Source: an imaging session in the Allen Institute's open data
# Before and after a drink: motor cortex in a mouse that earned water without learning

One neuron in this mouse's motor cortex was wired to a water spout. When the neuron fired, the spout moved towards the mouth. The arrangement is meant to teach the brain to use that neuron, and here there was no sign that it did. The mouse earned water on 43 of 70 trials, about what the cell's untimed activity would have earned, helped by a spout that also crept forward on its own.

The surrounding cells were nevertheless tightly organised around drinking. Three cells switched on when the spout hovered just short of the tongue. Nearly all cells fell quiet while the mouse drank. One fired half a second after the last lick, almost every time. Others returned over the next 3 to 30 seconds. The wired neuron fell quiet too, but otherwise burst as often between trials as within them.

## The system and the experiment

The cells lay 125 µm below the surface of primary motor cortex, in upper layer 2/3. Excitatory neurons in this layer combine sensory and other long-range input and pass the result to the deeper neurons that project to the brainstem and spinal cord. In this nine-month-old female they made the calcium indicator GCaMP6s, which brightens for a second or more when a cell fires. A two-photon microscope followed 23 hand-picked cells about 19 times a second, for four minutes of rest and then 17 minutes of the task. Responses are given as percentage increases over each cell's baseline brightness. A "burst" is a distinct rise of at least 80%.

Each trial began with the spout, or port, pulling away from the head-fixed mouse, followed by a tone. Activity in one cell, the conditioned cell, then drove the port back in steps of about half a millimetre. If it covered 11 steps within ten seconds, the trial was a hit and the next lick released water. Otherwise it was a miss. The next trial waited until the conditioned cell was quiet.

Other work shows that mice usually learn this within minutes. Across many sessions, Daie and colleagues (2026, bioRxiv preprint) found that the conditioned cell's response roughly doubled by trial 40 while most neighbours changed little. What follows comes from one session in one mouse, whose earlier training is not recorded. The mechanisms offered are interpretations.

## 1. The conditioned cell moved the port but did not improve

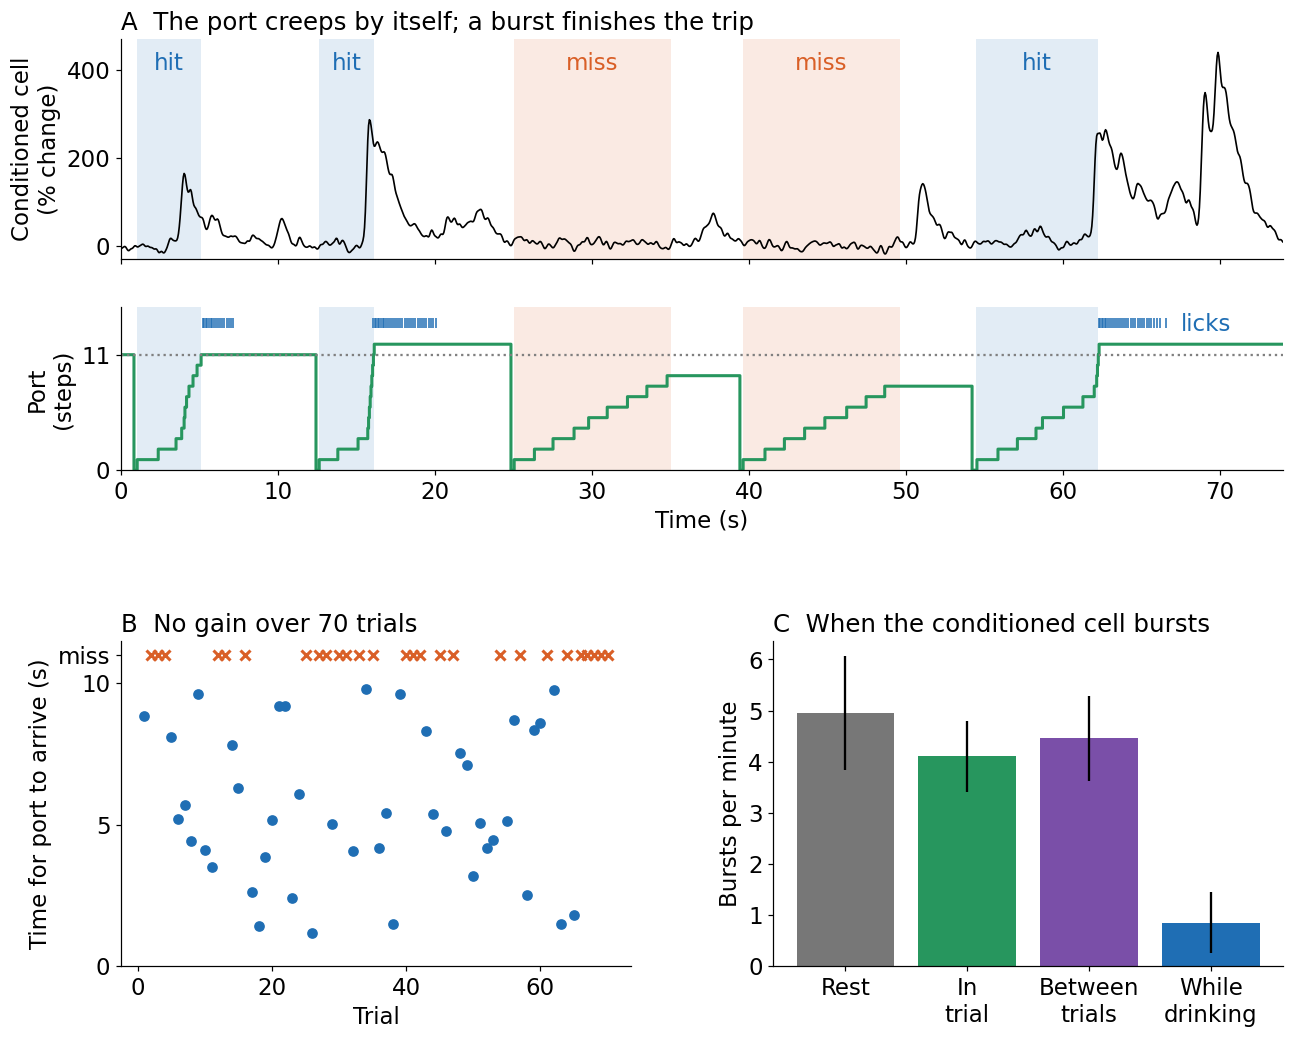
The link itself worked. The conditioned cell's brightness correlated with the port's stepping at 0.76, against at most 0.22 for any other cell. It burst during or just before 34 of the 43 hits, and only 2 of the 27 misses.

But the port did not depend on the cell alone (panel A). With the cell silent, it still took a step every 1.3 seconds. On nine trials in which the cell never registered as active, the port typically covered 8 of the 11 steps. The creep never earned water unaided, but it left the cell only about three steps to supply.

Nothing improved with practice (panel B). There were 22 hits in the first half of the session and 21 in the second, and the time to success showed no trend around its median of 5.2 seconds. The cell burst 4.0 times a minute during trials in the first half and 3.9 in the second. With nothing to gain, it burst 5.0 times a minute at rest and 4.5 between trials, drinking aside (panel C). It made no burst in the last 84 seconds, and the final five trials failed even though the activity threshold had been lowered twice.

Nor was its firing clearly aimed at the trials. Sliding its activity to arbitrary times and replaying it through a model of the port gave hits on 58% of trials (95% range 51–64%), against the real 61%. A replay starting only from quiet moments, as real trials did, gave 50%. A small benefit of timing is therefore possible, but was not established.

One guess is that the creep weakened the lesson. Learning needs the brain to link a particular burst to the port's approach, and here the port approached on every trial whatever the cell did.

## 2. Three cells fired when the port was almost within reach

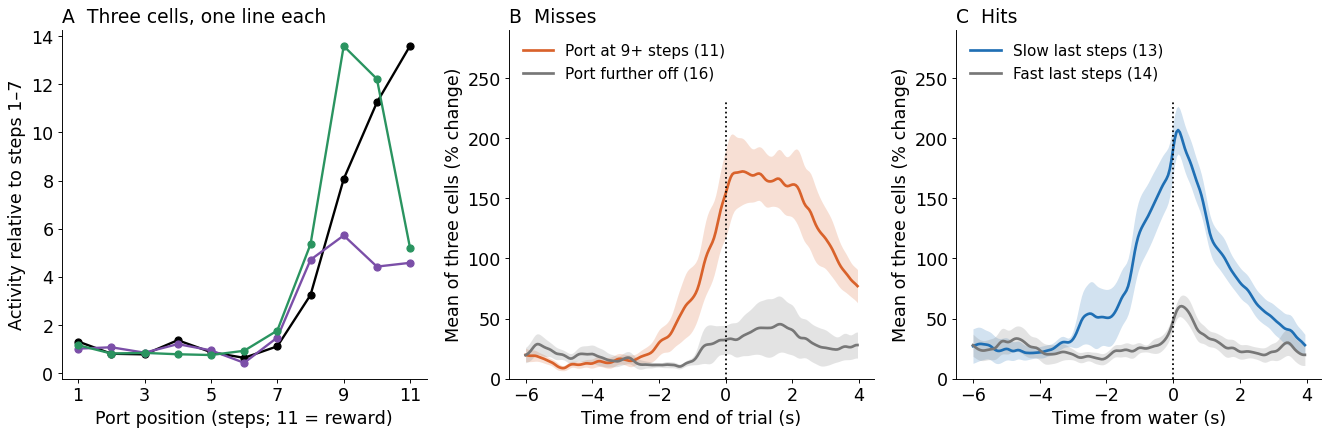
Three neighbours stayed nearly silent for the first seven steps of the port's journey and then switched on (panel A; activity here is corrected for the indicator's slow decay). At steps nine and ten they were 5, 10 and 13 times as active as before. This is the edge of the tongue's range. On 49 of the 50 trials in which the tongue touched the port, it first did so at step ten or later. The cells began one or two steps earlier, about half a millimetre to a millimetre short of contact.

They followed distance rather than elapsed time. Whether the port reached that zone early, midway or late in a trial, their activity was at least seven times that seen at the same stage with the port further off. Misses make the point well because they all last ten seconds (panel B; shading shows standard errors and brackets give trial counts). When time ran out with the port at step nine or beyond, the trio's median signal was 130%. When it ran out with the port further away, it was 10%, although 3 of those 16 trials did show a large response. Touch by the tongue was unnecessary: five near misses with no recorded lick gave 119%.

The cells were not simply announcing water (panel C). When the port took more than a second over its last two steps, they averaged 187% around the moment of reward. When a burst from the conditioned cell carried it through in under half a second, they averaged 49%. Their activity dropped by about four-fifths within roughly a second of water arriving, while the mouse went on licking. They were also quiet on the one trial in which the port arrived and no lick was recorded for 35 seconds.

One reading is that they accompany effortful reaching, with the tongue or jaw straining for a target it cannot quite meet. The brain shifted about three times as far in this zone as earlier in the trial, which suggests movement, though the cells were also active when the image was steady. Touch is an alternative: in the task as Daie and colleagues describe it, a pole on the port signals its nearness to the whiskers. Neither whiskers nor licks that hit nothing were measured. The three were correlated with each other (0.48–0.64) but often differed on single trials, so they do not look like one cell counted three times.

## 3. Drinking quietened almost the whole sample

The mouse drank in bouts of about seven licks a second. One might expect motor cortex to be busy during such vigorous movement. Instead, bursts fell from 3.3 per cell per minute at other times to 0.7 during drinking, a drop of 80%. Twenty-two of the 23 cells burst less often, including the conditioned cell.

Compared with the period when the port was approaching, 18 cells were reliably less active. Some of that fall was shared by all cells and may come from the surrounding mesh of axons and dendrites, the neuropil, whose light leaks into each measurement. With the shared part removed, 11 cells remained reliably suppressed and one was modestly more active.

Water was not needed to start the fall. Leaving aside the near-port cells, the conditioned cell and the cell described next, activity had already halved with the port at steps nine and ten. It also dropped by about 70% when a miss timed out, but largely recovered within two seconds. Drinking kept it low throughout the bout.

The basic rhythm of licking is known to be generated in the brainstem. These cortical cells seem concerned with what precedes and follows it. They may lose their excitatory input when the mouse stops other movements and settles to drink, or local inhibitory neurons, which were not recorded, may silence them.

## 4. One cell marked the end of drinking

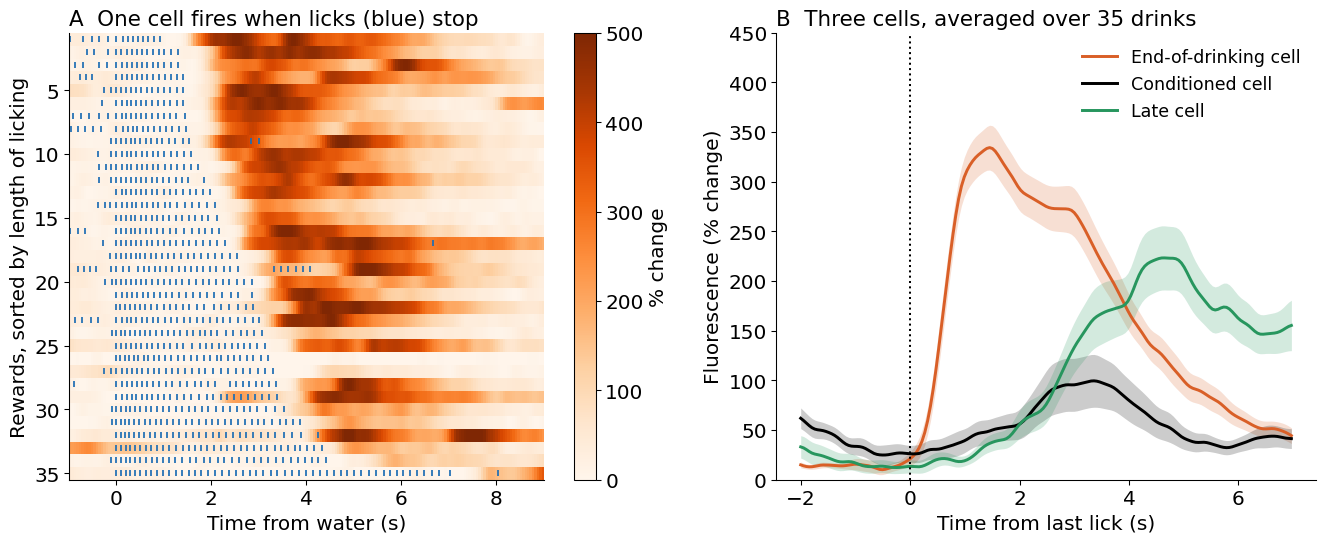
The most dependable response in the session came when licking stopped. One cell fired after 34 of the 35 drinking bouts that ended before the next trial began, with a median peak of about 440%. It had doubled in brightness a median of 0.53 seconds after the last lick, and the middle half of those delays lay between 0.35 and 0.62 seconds. Its average signal stayed above half its peak for about three seconds.

Timed from the reward, this would look like a slow and variable response to water. But the bouts lasted from 0.9 to 7 seconds, and the cell's onset moved with their ends (panel A). Its strength varied more than its timing: the six weakest peaks, all under 250%, followed bouts longer than three seconds.

Stopping alone did not seem sufficient. Seven short bouts of licking at a dry port produced no comparable response, with a median peak of 34%. The cell was also quiet at the end of 26 of the 27 misses. When the mouse was still licking as the next trial pulled the port away, the cell responded on only three of eight occasions. Against a strict link to water, it fired once, strongly, during the 35-second wait in which no lick or reward was recorded.

Because its signal rose after the last contact, this cell is unlikely to be what stops the licking. It differs in this from the cerebellar Purkinje cells described by Gaffield, Sauerbrei and Christie (2022, eLife), whose activity ramps before a bout ends and whose stimulation can end one. It more probably reflects the next act, such as swallowing, closing the mouth or shifting posture. Daie and colleagues also noted population activity locked to the end of consumption.

The length of the bout depended, unexpectedly, on how the port had arrived. When it stopped at step 11, recorded licking lasted a median of 2.1 seconds. When it overshot by a step or two, licking lasted 4.4 seconds. Stronger activity in the conditioned cell just before reward went with longer bouts (rank correlation 0.65). The simplest explanation is mechanical: a strong burst pushes the port closer, where licks reach it, and register, more easily.

## 5. Other cells returned loosely after the drink

The conditioned cell's average signal peaked about 3.4 seconds after the last lick (panel B above), but it burst after only 12 of the 35 bouts. Ten bursts began between 1.5 and 3.5 seconds after drinking, against six expected from its rate when not drinking, too few to establish a preferred time.

Thirteen of its 15 largest bursts fell outside trials, but the task's rules largely account for this. A burst ends the trial and the next waits for quiet, so the rest of any flurry lands between trials. The same activity in shuffled order, run through those rules, put 11 of the 15 there on average (95% range 8–13).

A third, late cell peaked about 4.7 seconds after the last lick, often just as the next trial began, so it resembled a cell preparing for the trial. Its signal before the trial averaged about 250% when licking had ended more than three seconds earlier, and only about 50% when licking had ended more recently. Part of its apparent anticipation may therefore be recovery from drinking. Yet it also rose, from about 100% to 170%, before trials that followed a miss, so it may carry some of the preparatory activity reported in this task.

## 6. Some cells favoured at rest took tens of seconds to recover from water

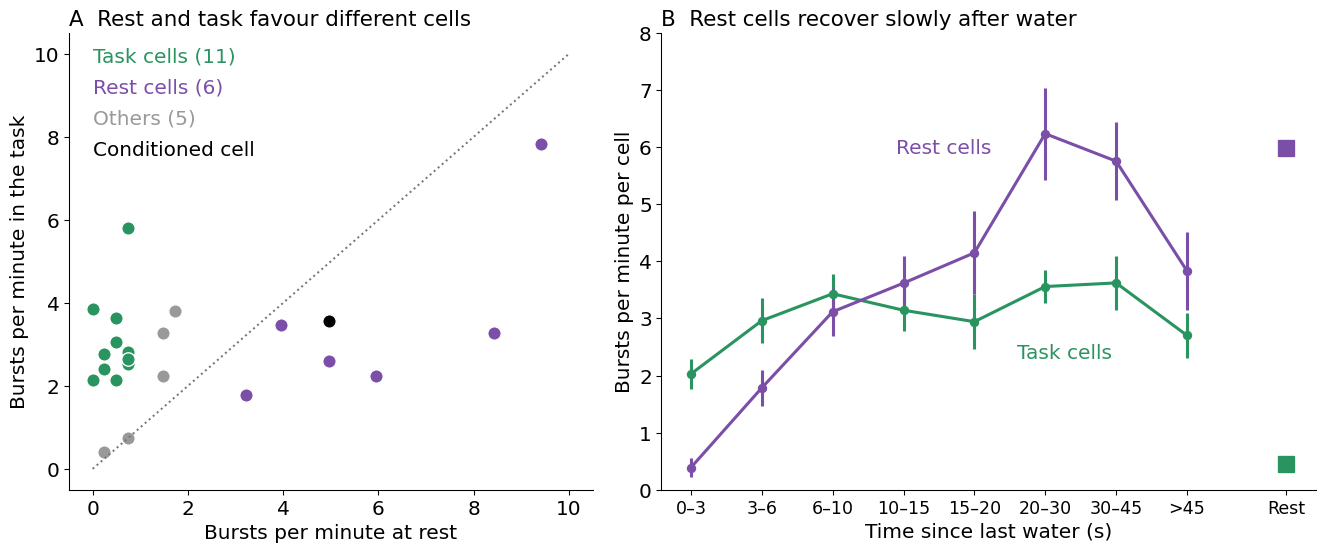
Different cells were active in the task and in the single rest period before it (panel A). Eleven of the 22 neighbours burst more than three times as often in the task as at rest, averaging 3.1 against 0.45 bursts a minute. These task cells included the three near-port cells and the end-of-drinking cell. Six others burst more at rest, averaging 6.0 a minute against 3.5 in the task. A cell's rate at rest said little about its rate in the task (rank correlation 0.25, not reliable).

The two groups recovered from water at different speeds (panel B). Task cells were back to their usual rate within about six seconds. Rest cells fell to 0.4 bursts a minute in the first three seconds, reached 3.1 by 6–10 seconds, and regained their resting rate only after 20–30 seconds. The slow part of this climb remained when only time within trials was counted, but was reliable only in the first half of the session. Three of the six cells carried most of it.

Successive rewards usually came sooner than that, so these cells stayed below their resting rate through a run of hits and returned after a miss. The population thus carried a trace of the last outcome into the next trial. On a scale where 0.5 is chance and 1 is perfect, the neighbours' activity just before a trial distinguished a preceding hit from a miss at 0.92, tested on held-out trials. The lingering signal of the end-of-drinking cell did as well alone. Without it and the near-port cells, the score was 0.77. The neighbours still scored 0.70 two to four seconds into the new trial, and less thereafter.

This trace had little evident effect on performance. Hits followed 63% of hits and 58% of misses, and activity before a trial did not reliably predict its outcome (0.60).

A plausible mechanism is a slowly fading state of arousal or posture that each reward renews. It need not be a dedicated memory of success. It was also not a simple slide back into rest. Task cells stayed active through long dry spells, and rest cells fell again, to 3.8 bursts a minute, in the six spells lasting over 45 seconds.

## 7. Trial cues evoked small, widespread responses, and preferences held steady

Ten of the 23 cells brightened at the start of a trial, by 13–45%. The port's withdrawal, the tone and the first step came too close together to tell which was responsible. Single steps of the creeping port also reached this patch of cortex. The average signal began to rise about 0.1 seconds after an isolated step and gained about 10% by 0.7 seconds, with reliable increases in 13 cells.

The step responses looked so alike across cells that neuropil probably contributes. Removing the shared signal left seven cells responding to trial onset and eight to steps. Sound or whisker input, or a small movement made in response, could supply them. Either way, the circuit had prompt news of the port's motion, so a complete lack of feedback is unlikely to explain the failure to learn.

Most cells kept their roles throughout. Each cell's pattern of activity around trial onset, reward and the last lick correlated between the session's halves at a median of 0.76. That is close to the 0.82 between alternate trials and far above the 0.23 between different cells. The end-of-drinking cell scored 0.98 and the conditioned cell 0.91.

## How far the evidence goes

The cells were chosen by the experimenter, so their proportions do not describe layer 2/3 as a whole. Brain motion, sampled about once a second, explained a median of 3% of a cell's variation and at most 11%. Baseline brightness faded by about 9% over the task, and by 11% in the conditioned cell. This may have made late trials harder, but that cell's activity was also flat when measured against its own fading baseline.

The apparatus scheduled a blue-light period, typically 2.4 seconds long, after every trial. The records do not say whether light was delivered or where. Its timing cannot account for the near-port cells or the quiet of drinking, which began earlier, or the end-of-drinking cell, which followed the licks. It did coincide with the dip after misses, which could reflect either the light or the port stopping. An influence on the slower changes or on learning cannot be excluded.

The largest gap is the body. Only the tongue's contacts with the port were available, with no measure of jaw, paws, whiskers or pupil. The timing of these cells around a drink is well measured, but the movements and internal states behind it are inferred.

